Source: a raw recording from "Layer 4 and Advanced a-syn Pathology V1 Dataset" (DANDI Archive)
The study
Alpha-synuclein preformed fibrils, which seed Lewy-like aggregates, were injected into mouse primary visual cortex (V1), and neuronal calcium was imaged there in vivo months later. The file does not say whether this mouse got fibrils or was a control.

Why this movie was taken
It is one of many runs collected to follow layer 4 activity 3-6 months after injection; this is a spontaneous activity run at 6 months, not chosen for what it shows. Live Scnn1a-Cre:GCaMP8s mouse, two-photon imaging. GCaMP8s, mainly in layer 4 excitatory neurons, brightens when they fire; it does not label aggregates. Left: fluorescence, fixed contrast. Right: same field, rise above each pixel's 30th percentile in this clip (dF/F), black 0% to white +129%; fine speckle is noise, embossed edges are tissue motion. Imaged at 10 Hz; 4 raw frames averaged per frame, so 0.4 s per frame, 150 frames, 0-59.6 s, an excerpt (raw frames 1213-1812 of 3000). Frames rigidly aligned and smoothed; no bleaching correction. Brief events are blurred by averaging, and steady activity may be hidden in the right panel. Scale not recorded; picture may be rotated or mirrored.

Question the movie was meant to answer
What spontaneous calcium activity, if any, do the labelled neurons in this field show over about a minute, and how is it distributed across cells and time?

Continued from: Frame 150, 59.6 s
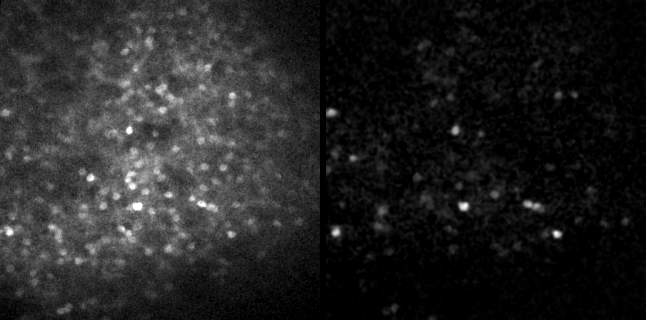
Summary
Layer 4 excitatory neurons combine thalamic and recurrent input; when they spike, calcium enters and GCaMP8s brightens. Here, well over a hundred labelled somata were discernible, but only small, changing subsets rose strongly at once. Of two very strong cells at 0 s, one lost half its rise by 1.6 s and the other faded over about 5 s. A lull near 4.8 s gave way to a staggered wave at 5.6 s. From 8 to 20 s, firing moved among cells left of centre, at the dark gap and lower in the field, with diffuse signal highest at 16.4 s. The deepest lull came at 22.0 s. Afterwards a mostly new set took over, led by the soma touching the earlier left-of-centre cell, which stayed strong with dips to about 41 s, through a lull at 31.6 s and a wider wave at 37 s. A low at 43.6 s and a brief wave at 44.4 s brought in three distant neurons, all very high from about 47 to 52 s; two lasted to 54.4 s. A fast, sparse wave followed at 58.4 s. Spikes were not recorded, so sustained firing is inferred. Movement clearly blurred some steps, as at 8.0 s.

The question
The neurons show continual but sparse spontaneous activity: typically about 15, and at most about 28, of nearly 300 responsive spots stood more than 40% above their surroundings at once, scattered among quiet neighbours. Short events of a second or two (18.4-19.2, 41.2-42.4 s) mix with rises lasting many seconds (24-30, 46.4-54.4 s). Membership turns over in steps: the active pattern changes most near 8, 23, 44 and 55 s, the middle two just after lulls. Other spontaneous and visual runs in the dataset also show stepwise turnover and diffuse swings of similar size, so neither is special to this recording. Strong responders favour the left and centre, but so do clearly imaged somata. The movie answers partly. Sparseness and turnover are clear; spike rates, weak or steady activity and true synchrony are not, because of averaging, the percentile baseline, full-scale signals in the brightest cells and tissue movement. It cannot show any alpha-synuclein effect.

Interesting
1. A few neurons stay active through population lulls, such as the left-of-centre cell at 31-32 s, yet most of the active set is replaced near 23 and 44 s. Strong recurrent support, persistent selective input or raised intrinsic excitability could hold a set, and a pause in shared drive could reset it. The persistence is clear; its cause is unknown, and a small depth shift could add to the turnover, most likely near 55 s. Targeted patch recording, volumetric imaging, and comparison of fibril and control mice would test it.

2. Diffuse signal swings by about 14% either way and, over the minute, tracks mean somatic activity closely (correlation about 0.8 after local background removal), although individual cells can ignore it, as two did at 52.8 s. In layer 2/3 of mouse V1, neuropil fluctuations are coherent over at least 200 µm [PMC5519560], so this may report widespread shared input. Out-of-focus somata could contribute; a structural second channel and axon-targeted thalamic GCaMP would help.

3. Neighbours can alternate or overlap. The two touching somata left of centre are nearly exclusive, one active at 0-3, 8-11 and 16-17 s and the other at 23-42 s, whereas the lower-left-edge pair rises and falls together. The lower-right cell overlaps first with one neighbour (42.8 s), then another (51.6-56 s). Local competition or different inputs could cause this. Confidence is moderate, since light may overlap; higher-resolution imaging and single-cell optogenetic stimulation would test it.

